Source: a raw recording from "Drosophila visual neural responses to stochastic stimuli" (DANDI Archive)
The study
The authors alter ion channel expression in single cell types of the fly motion-detection circuit and ask how input timing relates to speed tuning. T4 (light edges) and T5 (dark edges) are direction-selective; T4 receives excitation from Mi1 and Tm3 and inhibition from Mi4 and CT1.

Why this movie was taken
It is one of many recordings, not chosen for its content. By its label (T4T5_GC6f_TNT) this female is a genetic control: tetanus toxin transgene with no target cell type. The optic lobe of the living fly is imaged by two-photon microscopy (930 nm); T4 and T5 carry GCaMP6f, brighter as calcium rises. Left: fluorescence, fixed contrast. Right: dF/F against each pixel's 25th percentile in this clip, from -26.4% (black) to +524.6% (white), dim pixels damped. Raw frames 1-780 of 12762, four averaged per frame, give 195 frames over 0-59.69 s (about 0.31 s each), assuming 13 Hz (the series header says 3 Hz, taken as an error). Smoothed 1 px; apparently already motion-corrected, so margins or jumps may be artefacts; bleaching uncorrected. Horizontal stripes or uniform flicker are probably stray stimulus light. The session used visual stimuli, but what was shown during this clip is not stored. Scale not recorded; orientation may be rotated or mirrored.

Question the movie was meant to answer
Does calcium signal in T4 and T5 change during the session in this control fly, and if so when and where?

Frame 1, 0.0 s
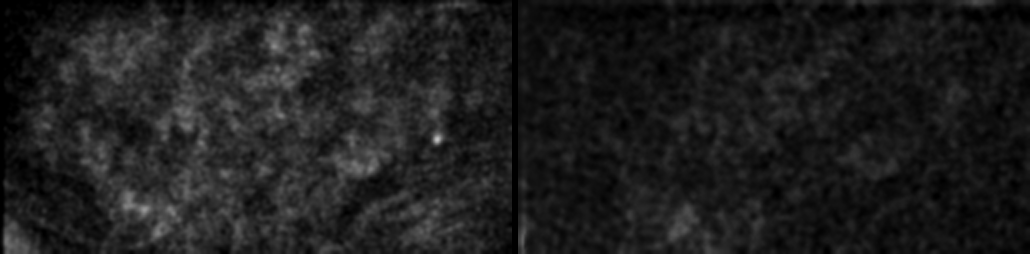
T4 and T5 neurons turn changes in light into direction signals. In other work, T4 dendrites in the medulla combine Mi1 and Tm3 excitation with Mi4 and CT1 inhibition arriving at different times and points, so an edge moving in the preferred direction drives the cell and the opposite direction suppresses it. T5 does the equivalent for dark edges in the lobula. Both send axons to the lobula plate, where four layers each receive one preferred direction (PMC5582866). Depolarization opens voltage-gated calcium channels, and GCaMP6f reports the calcium that enters. With no target cell type for tetanus toxin, transmission should be intact, so this fly gives the baseline for normal circuit responses.

At the start, the cells probably hold slightly raised calcium. GCaMP6f fluorescence across the broad, mottled neuropil, probably packed T4/T5 terminals or dendrites, is about a fifth above its typical level in this clip. The streaked area beside it, perhaps a tract of neurites, is only about 3% above, which suits local calcium better than stray light. dF/F is still low, with faint patches mainly along the neuropil's lower part, including the one in the close-up. The compact bright spot has no matching dF/F rise, so it more likely reflects concentrated indicator than a calcium event.

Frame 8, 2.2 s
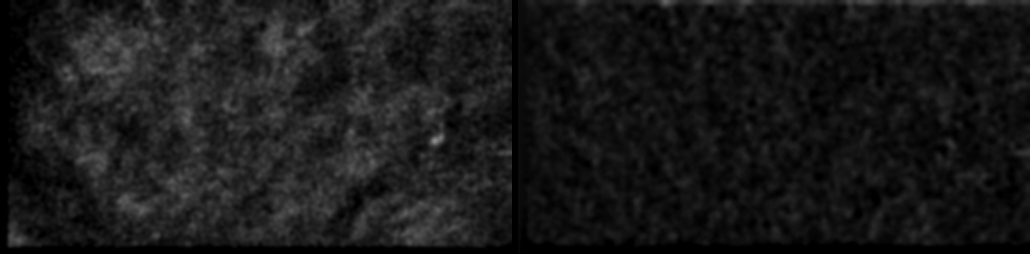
T4/T5 processes across much of the neuropil go through a brief calcium rise and then settle. About 0.3 s in, mean GCaMP6f fluorescence of the neuropil reaches nearly 1.5 times its later level, brightest in patches in the upper-middle neuropil and along its lower part. The presumed tract rises only about 5%, so stray light or a change in detector gain, which would lift both alike, is an unlikely cause. The response may be to the onset of a stimulus or of the imaging laser, which the fly could see, but the cause is not recorded. The compact spot smears at the peak, so tissue movement may have contributed.

The brightest patches fade by 0.6 s, while the broad elevation declines more slowly, from about a fifth above rest at 0.6 s to near rest by 2.2 s. Calcium clearance and GCaMP6f unbinding would give such a fall, perhaps with some drive lingering. No group travels across the neuropil, and no sustained drive follows. The faint patches in the first note now look like the beginning of this rise.

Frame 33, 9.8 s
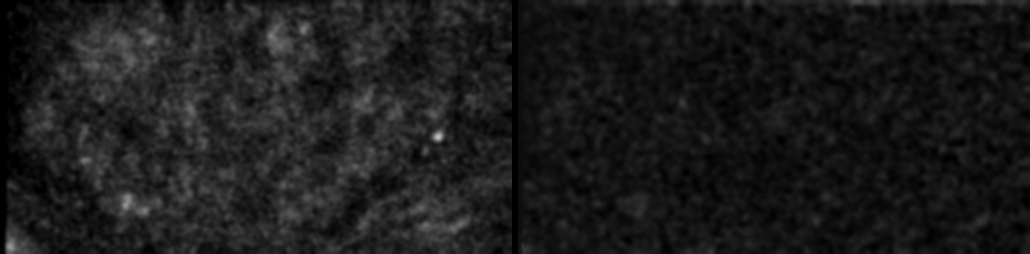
T4 and T5 processes stay close to resting calcium for most of this interval, then show hints of weak, local activity near its end. From 2.2 to 7.4 s, dF/F is flat apart from pixel noise, so the cells receive no sustained drive strong enough to register. At 8.6 s, two faint patches appear, one beside the compact bright spot and one at the adjacent margin. Both are gone by 9.8 s; from 9.5 s a different small patch rises in the lower neuropil, where GCaMP6f fluorescence also brightens.

Different sites at different times would fit brief depolarization of a few columns or branches, perhaps as a stimulus crosses their receptive fields, but spontaneous input is equally possible. Slight tissue movement could explain the patches by the spot and margin; the lower patch, with its matching fluorescence, is the better candidate. The compact spot blurs at 2.2-2.8 s and is sharp again by 3.4 s while dF/F stays flat, so it probably marks concentrated indicator that passes briefly out of focus, and that shift by itself creates no apparent calcium response.

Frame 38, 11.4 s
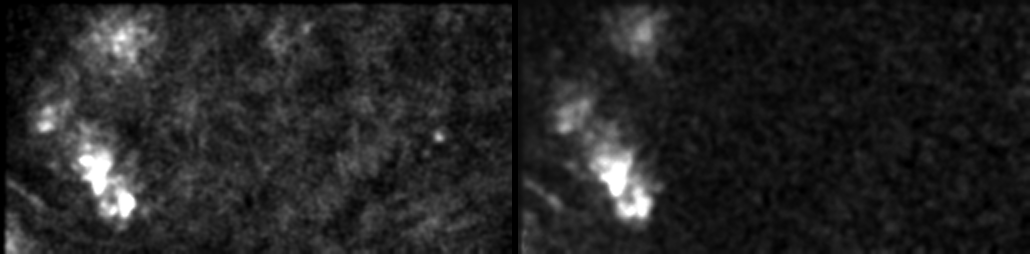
A subset of T4/T5 processes along one edge of the neuropil now fires the first strong, unambiguous calcium response. The cells stay near rest until 10.8 s, and the weak lower patch fades, so it was not a steady ramp into this event. By 11.1 s a cluster midway along the edge rises, with a fainter band below it and a thin neurite just outside. By 11.4 s the lower clusters reach the top of the dF/F scale, a several-fold rise in about 0.3 s, and a separate upper patch joins while the middle cluster stays moderate.

Such a rise suggests strong depolarization opening many voltage-gated calcium channels. The staggered recruitment would fit an edge crossing neighbouring receptive fields, though differing latencies are also possible. The rest of the neuropil stays silent, perhaps because its columns are unstimulated or prefer other directions. The unchanged compact spot and the localized pattern argue against movement or stray light.

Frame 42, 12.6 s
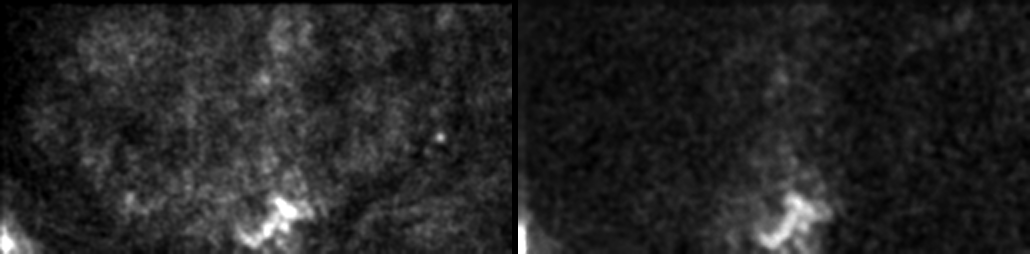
The active zone of T4/T5 processes now sweeps along the lower neuropil, neighbouring groups rising as earlier ones recover. The strong dF/F at the original edge has moved inward by 11.7 s, splits into several clusters by 12.0 s, weakens at 12.3 s, then brightens about midway along the margin at 12.6 s. The first sites are almost back to baseline by then, so each holds high calcium for only about a second or less. The upper patch fades too, and a weaker band moves inward through the neuropil roughly in step.

This progression favours an edge or bar crossing the receptive fields of successive retinotopic columns; the silent regions in the last note were probably just not yet reached. Uneven strength along the path may reflect stimulus, subtype or indicator differences. The steady compact spot argues against tissue movement. A separate labelled structure at the lower corner, beyond a dark gap, roughly doubles its GCaMP6f fluorescence by 12.0 s and is already easing at 12.6 s. It is perhaps another T4/T5 compartment driven in the same pass; only the bright strip at the very margin looks like an edge artefact.

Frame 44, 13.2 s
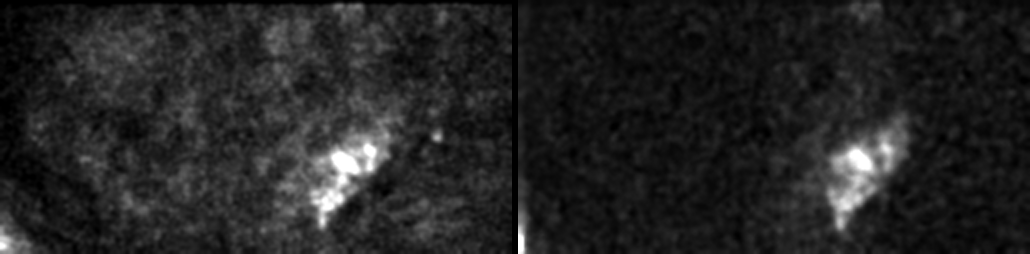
The wave of calcium keeps travelling through successive groups of T4/T5 processes, now along the neuropil's border toward the compact spot. By 12.9 s the group active at 12.6 s has fallen to a faint haze, while a new group beside it has reached the top of the dF/F scale and a weaker one has risen further along. By 13.2 s the peak has moved on to that further group, although its predecessor is still moderately active. This overlap would fit either a moving stimulus broad enough to span several columns or calcium clearance and GCaMP6f decay lagging behind the drive.

The response stops sharply at the border with the streaked tissue, as expected if that is a tract of neurites with less calcium entry or little indicator. The weak inner band fades, and a small patch appears further along at the upper margin, so it may still be advancing in step. The corner structure keeps dimming, as a brief response in a separate compartment would.

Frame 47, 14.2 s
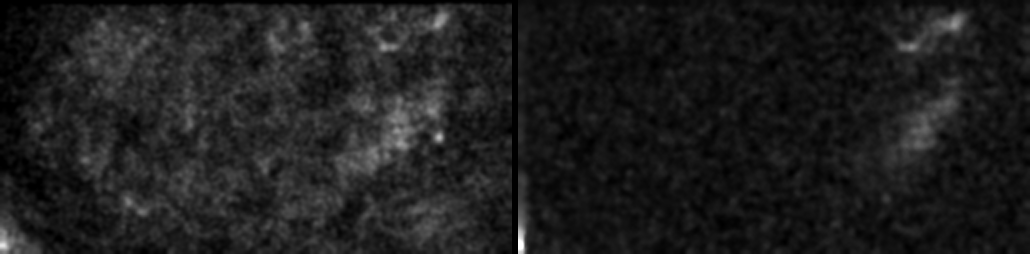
The calcium wave reaches the end of its path and dies out, so the last T4/T5 processes are probably losing their drive. At 13.5 s the group nearer the compact spot is the strongest, with several clusters at the top of the dF/F scale, while the group behind it is already a faint haze. By 13.8 s the peak is narrower and slightly further on, and by 14.2 s only a weak residue remains. That fast fall fits calcium clearance and GCaMP6f unbinding. No new group lights up beyond, as if the stimulus had left the receptive fields sampled here or the retinotopic map ends.

A second set of processes, near the upper margin, rises from 13.5 s and by 13.8 s forms two patches joined by a thin band, which outlast the main response. With the earlier upper patch and weak band, this makes a parallel sweep that keeps within about 0.3 s of the main one at matching positions along the neuropil, perhaps in another layer or branch.

The corner structure is back near rest by 13.8 s. Only a strip at the extreme margin stays bright, where the image border has shifted, so that remnant is probably an artefact.

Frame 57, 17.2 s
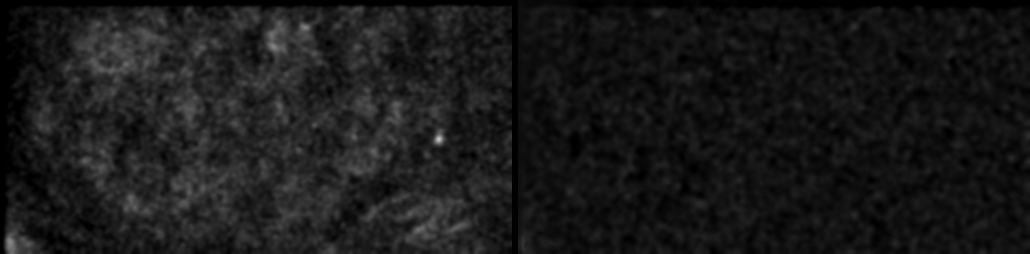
T4 and T5 processes return to rest and stay there, as expected once the drive that carried the wave has ended. By 14.8 s both the residue near the compact spot and the two patches at the upper margin have reached baseline. Calcium clearance and GCaMP6f unbinding therefore finished within about 0.6 s, and the upper set outlasted the main response only briefly. From then to 17.2 s no group rises again, so I see neither a rebound nor a return sweep. A stimulus that has left these receptive fields, stopped or changed to a non-preferred direction would all fit. The resting mottle persists, so the quiet reflects low calcium rather than loss of the imaged plane.

At 15.1 s the compact spot smears and leaves a small dF/F crescent, which is tissue movement. The bright strip at the extreme corner margin persists to 16.3 s, then vanishes by 16.6 s as a blank border returns there. That strip is therefore an edge artefact, unlike the brief rise in the corner structure during the wave.

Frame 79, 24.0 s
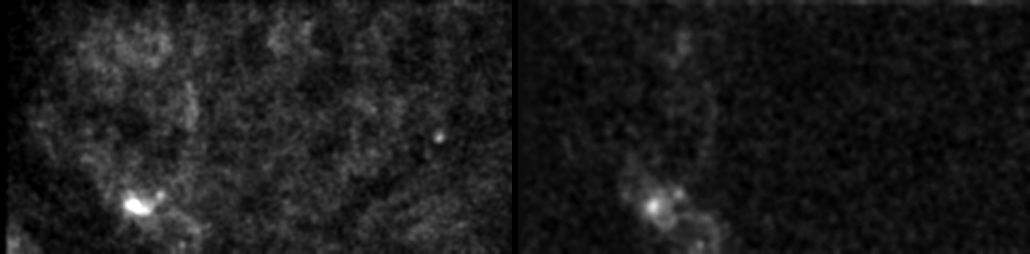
A second calcium response begins among T4/T5 processes at the neuropil's far edge and moves inward after about nine seconds at rest. No group rises above noise through 22.8 s. At 23.1 s a thin, beaded process along the edge where the first wave began lights up; it brightens at 23.4 s to about three times its baseline fluorescence, then fades by 23.7 s as a faint group stirs in the lower neuropil. By 24.0 s a compact cluster there has saturated its GCaMP6f fluorescence, with dF/F near 400%. This handover fits an edge or bar reaching successive receptive fields, few of them strongly driven.

At 24.0 s weaker signal also marks a curved, neurite-like process below the cluster and a thin strand and patches running inward toward the upper margin. These may be branches of the same cells or separately driven neighbours. The rest of the neuropil stays silent, so the drive is local.

The image shifts slightly at 23.4 s and the compact spot dims, but the edge process was already lit in the previous, steady frame, so movement is an unlikely cause. The flicker at the corner margin during the quiet period looks like an edge artefact.

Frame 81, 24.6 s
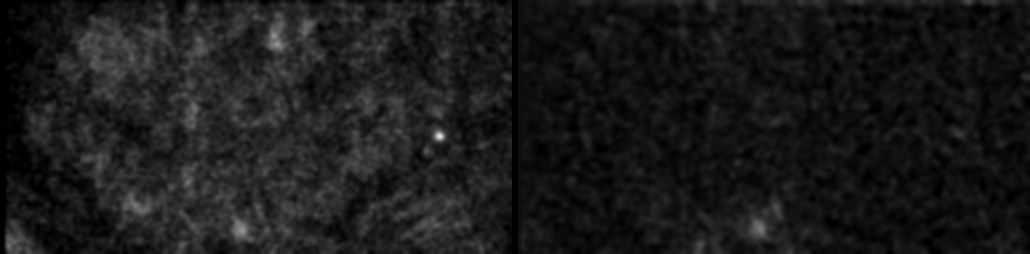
The second wave keeps travelling: neighbouring T4/T5 processes take over from one another along the lower neuropil toward the compact spot, the same general direction as the first sweep. By 24.3 s the saturated cluster has dropped to a faint haze, while the curved process below it persists and a small site beside that process brightens. By 24.6 s these have nearly returned to baseline and a new, weaker patch has risen further along, in both GCaMP6f fluorescence and dF/F.

This order makes the curved process more likely a separately driven neighbour than a branch of the first cells. An edge or bar crossing successive receptive fields would explain it. The active zone is narrower than in the first wave, with no clear difference in pace. The thin inner strand also moves along between 24.0 and 24.3 s, reaching from the lower group toward the upper margin, and then fades; this is a faint parallel response roughly in step with the main one. The compact spot stays in place, so movement is unlikely to create this progression.

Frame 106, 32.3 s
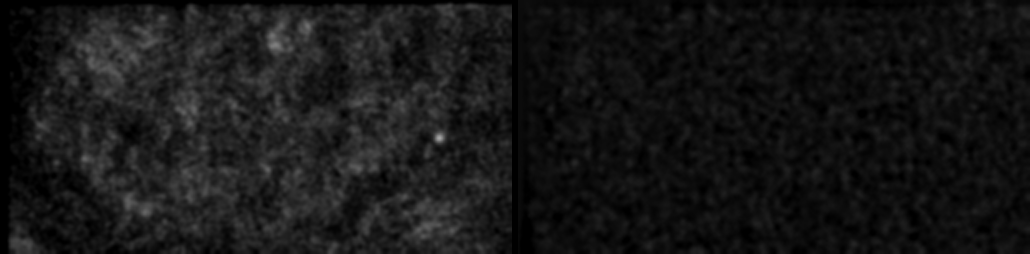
The second calcium wave reaches the far end of its path in two parallel sets of T4/T5 processes, which then return to rest. At 24.9 s a patch in the lower neuropil and another at the upper margin rise together. By 25.2 s the lower response has moved to the border with the streaked tissue, while the upper one forms two bright patches joined by a thin band, much as at the end of the first wave. Only the border group is clear at 25.5 s, and by 25.8 s it is a faint, diffuse rise next to the compact spot. The same columns were probably crossed in the same order as before, with weaker drive or fewer cells recruited. The upper set could be another layer or other branches of the same cells.

The run from the far edge to here takes about 2.5 s, similar to the first sweep.

Apart from a faint upper patch at 26.8 s, no group rises above noise through 32.3 s, with no sign of rebound or a return sweep. The persistent resting mottle shows that the tissue stays in view, so the drive has probably ended or become ineffective.

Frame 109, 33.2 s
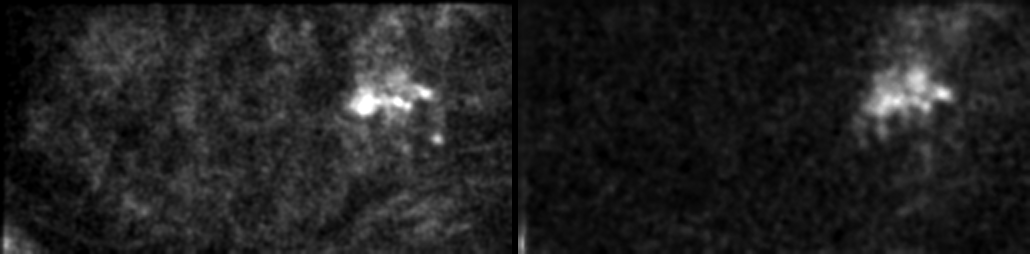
A third strong calcium response begins among T4/T5 processes that took little part in the earlier waves, and it travels another way. At 32.6 s GCaMP6f fluorescence and dF/F rise at the upper margin above the compact spot, with a diffuse haze beside it. By 32.9 s the margin group is stronger and patches appear deeper in the neuropil. By 33.2 s the margin has faded to a weak residue, while the deeper group has saturated its fluorescence and neared the top of the dF/F scale.

This handover, within about 0.6 s, suggests an edge or bar entering from another side of the retinotopic map. The earlier waves ran toward the compact spot's end of the neuropil; this one starts there and heads inward, so cells with another preferred direction may be responding, though layers cannot be assigned. The compact spot holds still, arguing against movement. Faint dF/F streaks in the presumed tract could be neurites sharing the calcium rise, or a slight shift.

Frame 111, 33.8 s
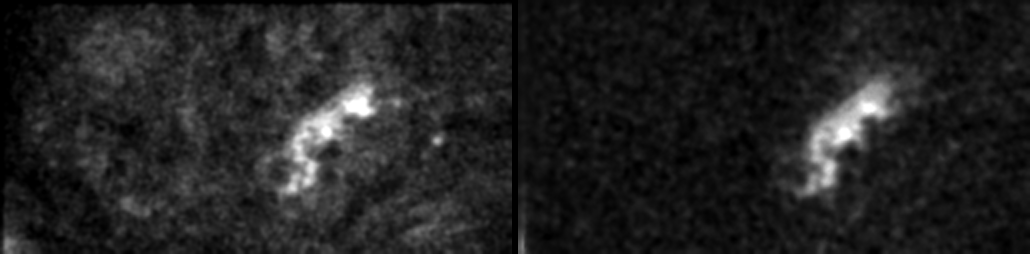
The third calcium wave strengthens and advances inward, recruiting T4/T5 processes beside, rather than within, those that carried the earlier waves. At 33.5 s the middle of the active group saturates both GCaMP6f fluorescence and dF/F, and finger-like processes light up ahead of it. By 33.8 s the peak has eased and calcium fills a narrow, oblique band reaching toward the lower neuropil, while the first deep clusters near the compact spot have nearly returned to baseline.

This handover supports an edge or bar crossing successive receptive fields. The band's scalloped side faces the border strip that rose about 300% in the first wave; that strip now rises only about 40%, while the band, which rose only about 60% then, nears 400%. Two adjoining strips with opposite sequences would suit neighbouring lobula plate layers of opposite preferred direction (in other work, layers 1 and 2, or 3 and 4; PMC5582866), though no marker identifies them. The stationary compact spot argues against tissue movement. The faint streaks in the presumed tract have largely gone, so their cause stays unresolved.

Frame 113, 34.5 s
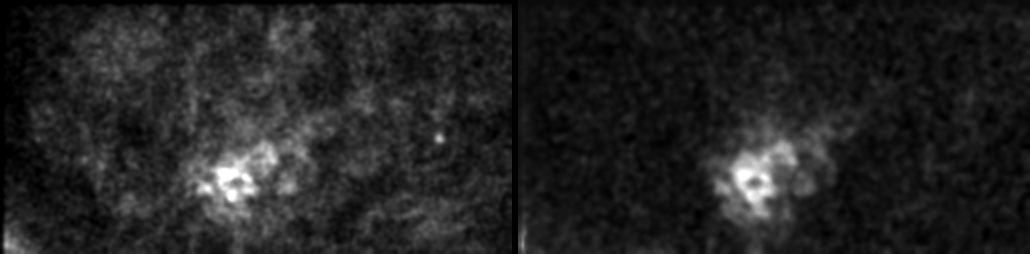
The third calcium wave keeps moving away from the compact spot, handing over to T4/T5 processes further along the lower neuropil. By 34.2 s the starting end of the oblique band has dimmed, while several clusters ahead of it brighten. By 34.5 s the band is only a faint haze, and a compact group beyond it dominates both GCaMP6f fluorescence and dF/F. This is roughly the reverse of the first two sweeps, which strengthens the case for an edge or bar moving the other way across the retinotopic map. The wave still keeps mainly to the inner strip: the most active processes so far hardly overlap those of the first two waves. Cells with the opposite preferred direction are therefore probably responding, though without the stimulus record or a layer marker this remains an inference.

The active processes now outline loops around darker centres, the clearest in the brightest group. They may be terminals or branches wrapped around unlabelled profiles, such as tangential-cell dendrites if this is the lobula plate, or a chance arrangement. The steady compact spot again argues against movement.

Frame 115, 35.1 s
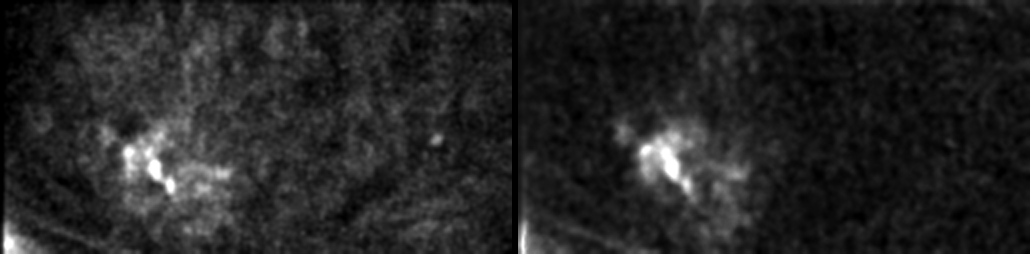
The third wave keeps travelling away from the compact spot, and the T4/T5 processes that led it begin to recover. At 34.8 s two saturated clusters lie at and just beyond the looped group, within a broad halo of moderate dF/F. By 35.1 s the peak has passed to fresh processes further along, leaving a weaker strip and haze behind that probably reflect calcium still being cleared and GCaMP6f decay.

The new peak is a beaded row lying across the direction of travel. It could be neighbouring columns driven together by one edge, or varicosities along a single neurite. The loops do not persist, so they may have been a chance arrangement of active branches, which weakens my idea of terminals around unlabelled profiles.

Faint patches toward the upper margin appear at 34.8 s, level with the main group, and fade by 35.1 s, a weak parallel response like the first wave's. The compact spot shifts only slightly, far less than the wave advances. The corner structure beyond the dark gap nearly doubles its fluorescence, together with a thin neurite beside it. As in the first wave, it responds when the main sweep is near this end, so it probably carries a real calcium signal.

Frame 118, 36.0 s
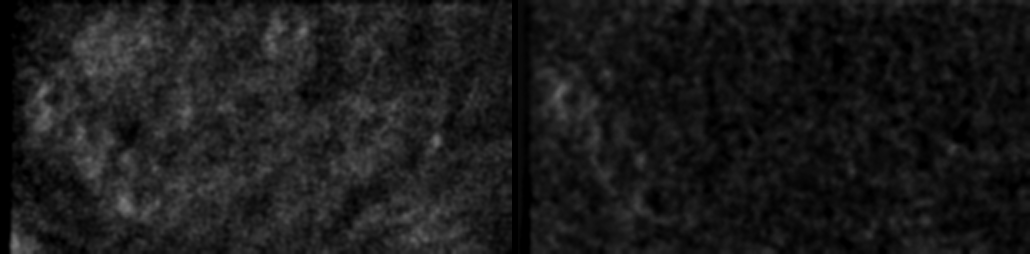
The third wave reaches the far edge of the neuropil and ends, so the last T4/T5 processes are probably losing their drive. By 35.4 s the beaded row has given way to a longer chain of bright clusters nearer that edge, with new groups lit at both ends. By 35.7 s a thinner, weaker chain lies further out, and by 36.0 s only a faint residue of dF/F lines the edge, consistent with calcium clearance and GCaMP6f decay.

Because the active row itself advances, it fits neighbouring columns driven together by an edge better than varicosities along one neurite. The wave finishes near where the first began and takes a similar time, about 3 s, supporting similar stimulus motion in opposite directions.

A faint upper patch rises at 35.7 s, within about 0.3 s of the main wave at that position, and is gone by 36.0 s. With the upper patches earlier in this wave, it fits a weak parallel sweep. Blank margins indicate a small image shift, but the compact spot barely moves, so displacement cannot explain the wave.

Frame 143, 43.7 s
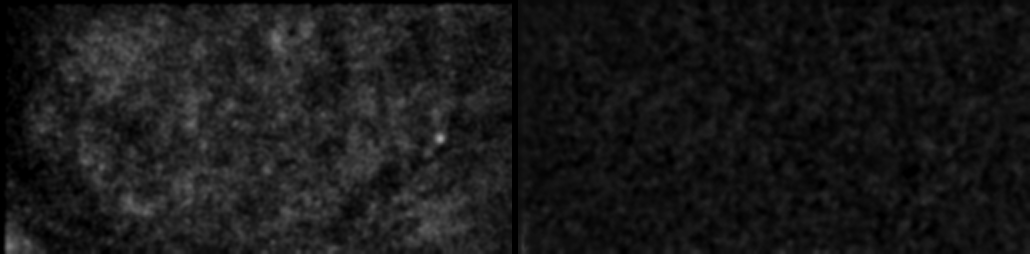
T4 and T5 processes return to resting calcium and stay there, so the third wave leaves no lasting change. The faint dF/F residue along the far edge is gone by 36.3 s, only about 0.3 s after it was last seen, as expected once calcium is cleared and GCaMP6f unbinds. From then to 43.7 s no group rises above noise, and there is no sign of rebound or a return sweep.

Each of the three waves has now been followed by several seconds of quiet. That would suit separate stimulus presentations, or motion these processes do not prefer, better than continuous drive. The resting neuropil fluorescence is within about 1% of its level at 16-23 s, before the second wave, so neither loss of the imaged plane nor marked bleaching explains the silence. Only the margin and extreme corner flicker, in keeping with an edge artefact.

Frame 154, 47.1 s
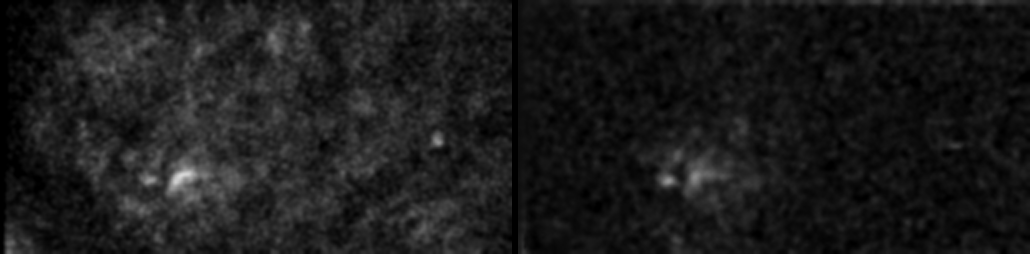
A fourth calcium wave crosses the T4/T5 processes, weaker than the third but running the same way, from near the compact spot into the lower neuropil. The cells stay at rest until 44.9 s. At 45.5 s GCaMP6f fluorescence and dF/F rise faintly beside the compact spot, and by 45.8 s only a scattered, equally faint signal remains slightly further inward. By 46.5 s a clear cluster with an oblique haze has risen in the mid-lower neuropil, and by 47.1 s it has recovered while two clusters further along are active.

The path and timing resemble the third wave's, so a similar edge or bar probably moved the same way. The smaller dF/F, around half the scale, and narrower active zone suggest weaker drive or fewer recruited columns, perhaps from lower contrast, a different speed or adaptation. The compact spot shifts slightly at 47.1 s, far too little to explain the wave.

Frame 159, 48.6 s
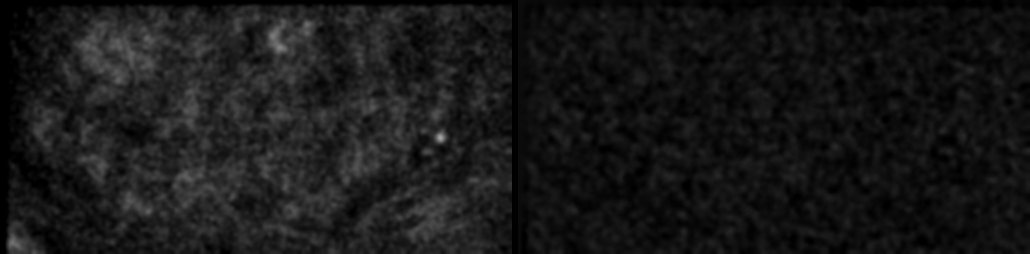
The fourth calcium wave peaks late, then nearly dies out before the far edge, and the T4/T5 processes return to rest. By 47.4 s the leading cluster has brightened to near the top of the dF/F scale, while the group behind it weakens to an arc. I called this wave about half-scale, but it is locally stronger than that, though still confined to few processes. By 47.7 s only a faint residue remains. At 48.0 s a barely visible haze lies nearer the far edge, where the third wave lit a long chain, so the drive there was probably weak or reached few columns. By 48.6 s the neuropil is quiet.

The collapse within about 0.3 s fits fast calcium clearance and GCaMP6f unbinding. At its peak the active group extends thin branches and encloses a small dark centre. Loops thus appear in a second wave, modest support for processes around unlabelled profiles. The nearly stationary compact spot argues against movement as the cause.

